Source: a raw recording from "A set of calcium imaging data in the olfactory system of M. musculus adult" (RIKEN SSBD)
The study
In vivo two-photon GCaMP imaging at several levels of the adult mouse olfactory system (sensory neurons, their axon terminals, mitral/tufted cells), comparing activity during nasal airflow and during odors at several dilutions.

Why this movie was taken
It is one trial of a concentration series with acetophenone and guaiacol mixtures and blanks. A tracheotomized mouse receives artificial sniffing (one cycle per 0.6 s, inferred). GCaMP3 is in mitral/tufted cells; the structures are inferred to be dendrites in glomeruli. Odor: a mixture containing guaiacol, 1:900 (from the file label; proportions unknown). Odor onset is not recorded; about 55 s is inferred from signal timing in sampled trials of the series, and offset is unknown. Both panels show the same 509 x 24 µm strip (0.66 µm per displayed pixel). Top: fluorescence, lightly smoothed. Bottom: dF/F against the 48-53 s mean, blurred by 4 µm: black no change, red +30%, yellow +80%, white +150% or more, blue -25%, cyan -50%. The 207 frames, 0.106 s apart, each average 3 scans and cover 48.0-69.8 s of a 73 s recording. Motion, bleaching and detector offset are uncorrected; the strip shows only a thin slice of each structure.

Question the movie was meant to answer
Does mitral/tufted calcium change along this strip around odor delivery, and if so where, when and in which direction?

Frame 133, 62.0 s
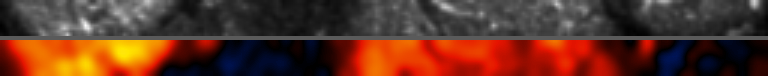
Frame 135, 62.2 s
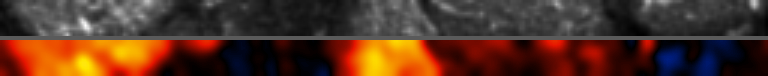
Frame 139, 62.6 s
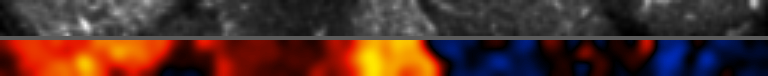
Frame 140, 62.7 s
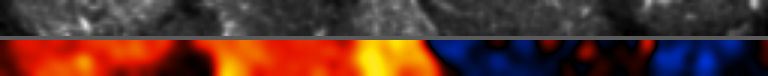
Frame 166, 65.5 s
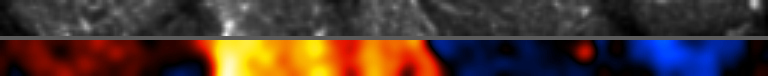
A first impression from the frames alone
The far glomerulus goes from excited to persistently lowered and nearly loses its sniff rhythm. Far tufts rise to about +80-87% early in odor, decline, and from 62.0 s sink to about -20%, staying at -11 to -18% at the end, with the sniff swing much reduced. The notes report only about -5% and a preserved swing without odor at this stage, and a similar, deeper deficit after 1:2700 guaiacol but not after the acetophenone mixtures. Loss of both tonic calcium and the airflow rhythm suggests that airflow-driven input itself is removed (adapted sensory neurons or inhibited axon terminals), rather than inhibition simply subtracted from tufts. Mice are known to have airflow-driven glomeruli, so odor may leave some of them temporarily blind to airflow.

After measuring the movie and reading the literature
Guaiacol odor leaves one glomerulus temporarily silent
In both guaiacol trials from one mouse, one smell-processing unit of the olfactory bulb dropped below its resting calcium level after the odor and nearly stopped following each artificial sniff for several seconds, although another unit beside it kept following every sniff strongly; why it does so is untested.

What cannot be tested comes first. No input or inhibition measurement exists here, so the cause is open, and the one indirect test, whether a larger odor response gives a deeper silence, came out against simple adaptation (Spearman +0.44, 20 patch-by-trial cases).

What is seen is clear. Glomeruli in this strip pulse with each artificial sniff even before odor; in the far patch the swing is about 10% of baseline. During the guaiacol mixture 1:900 its calcium more than doubles and the swing grows to about 21%. When responses collapse near 61-62 s, close to a transient in the blank that looks like the valve closing, the patch sinks through baseline and settles 24-29% below it in linearised fluorescence, or 13-16% in the blurred dF/F panel. The swing drops to 1.0%, just above a null of 0.3%, for about four seconds, then partly recovers, reaching 0.41 of its earlier size at the end. 'Persistently lowered' fits the level better than the rhythm.

Imaging faults do not explain it. The tissue does not shift, texture correlation is 0.97, a bright spot beside it stays within 2%, and patch B in the same frames swings by over 50%. Axial drift was only tested indirectly. Averaging three scans could not erase the rhythm in one patch alone.

The far deficit occurs in 2 of 2 guaiacol trials, 0 of 2 acetophenone trials and 0 of 1 blank. It is one instance of something wider in this field: 6 of 20 patch-by-odor-trial cases, in three patches and with both odors, become deeply lowered with little rhythm; none of 5 blank cases do. In Acpmix100 two patches fall silent while odor is still present. Level and swing also fall together along a common curve, so part of the swing loss may be indicator compression.

On cause, lost sensory drive (about 43%) and inhibition (about 42%) are close to even. For lost drive, suppressed mitral/tufted calcium usually comes with reduced glutamate (PMC8059884). For inhibition, the deficit is deeper at the weaker dilution and neighbours are active after guaiacol; but after Acpmix300 they reach the same activity while the far patch is normal. The first reader's argument that losing level and rhythm together excludes inhibition fails, because inhibition below threshold does the same.

The nearest opened paper is PMC8059884; what remains as new is the post-odor loss of both level and airflow rhythm in a glomerulus that odor had excited. The probable source paper could not be opened and may plot it. One mouse, one trial per condition, planes differing between odors: imaging sensory axons or glutamate after odor would decide.

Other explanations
1. Inhibition within or between glomeruli, on dendrites or sensory terminals, or receptor-level inhibition by lingering guaiacol. About 42%, not separable from the first with these data. For: summed activity of the other four patches is high after guaiacol (+1.45 to +3.44) and low after Acpmix100 (about 0 to +0.3); the deficit is deeper at the weaker dilution; suppressed and non-monotonic mitral/tufted glomeruli are described (PMC11908152). Against activity of imaged neighbours as sufficient cause: Acpmix300 reaches +3.11 with far at 0.96, and in Guamix2700 neighbours drop from +3.02 to +1.45 with far flat at 0.61-0.65. Unimaged neighbours are unknown.
2. Long after-hyperpolarisation of mitral/tufted cells. About 8%. Against: D spared, no scaling with response.
3. Indicator compression near the GCaMP3 floor. Contributes to swing loss: level and swing correlate over 68 windows below 1.05 (Spearman 0.78; 0.58 over 50 windows without far; windows not independent). It does not lower the level. About 5% as sole cause.
4. Axial drift, bleaching, stopped airflow: about 2%.

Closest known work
Nearest: PMC8059884 (opened). Same: suppressed mitral/tufted calcium with reduced glutamate, and sniff coupling that varies with odor and concentration. Differs: the passages read concern the odor period. Left as new: a post-odor loss of both resting level and airflow rhythm in a glomerulus excited by that odor.
PMC4585128 (opened): 30 s odor lowers later odor responses for minutes, peripherally. Differs: tests odor responses, not basal level or airflow rhythm.
PMC13116878 (opened): basal glomerular activity depends on sensory neuron firing and airflow, so a floor can be lost. Differs: nostril plug and drugs, not an odor after-effect.
PMC11908152 (opened): suppressed and non-monotonic glomeruli. Differs: no sniff rhythm after odor in passages read.
PMC7073388 (opened): respiration-locked glomerular calcium. Differs: nothing on offset suppression found by search terms.
PMC3610170 (opened): sniff-dependent glomerular signals and habituation. Differs: no such loss in passages read.
Iwata 2017, Inagaki 2020: not opened. All six papers were read in passages, not whole.

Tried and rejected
Rejected: XY drift, saturation, duplicate frames, global dimming; stopped airflow (B); imaged neighbours' activity as sufficient cause; prior response size as predictor (against my preferred mechanism). Not excluded: swing shrinking in proportion to the activity-dependent part of fluorescence, since the resting floor is unknown; and the common level-swing relation.

PROCESSING: averaging 3 scans (0.106 s) cannot remove a 0.6 s rhythm in one patch only, since B, D and the pre-odor far patch show it in identical frames. Color scaling and 4 µm blur do not apply to the upper panel, where I measured. The fixed display offset and clipping may exaggerate percentages (-29% against -16% in the dF/F panel). The strip is a thin single plane, not a projection, so what other parts of the glomerulus do is unknown. The excerpt ends at 69.8 s, so duration is only a lower bound.

PLANE MATCH: texture correlation with Guamix900 is 0.94 for Guamix2700 but 0.67-0.74 for acetophenone and near zero for the blank, which is brighter, so odor specificity rests on imperfectly matched planes. Guamix300 was not available.

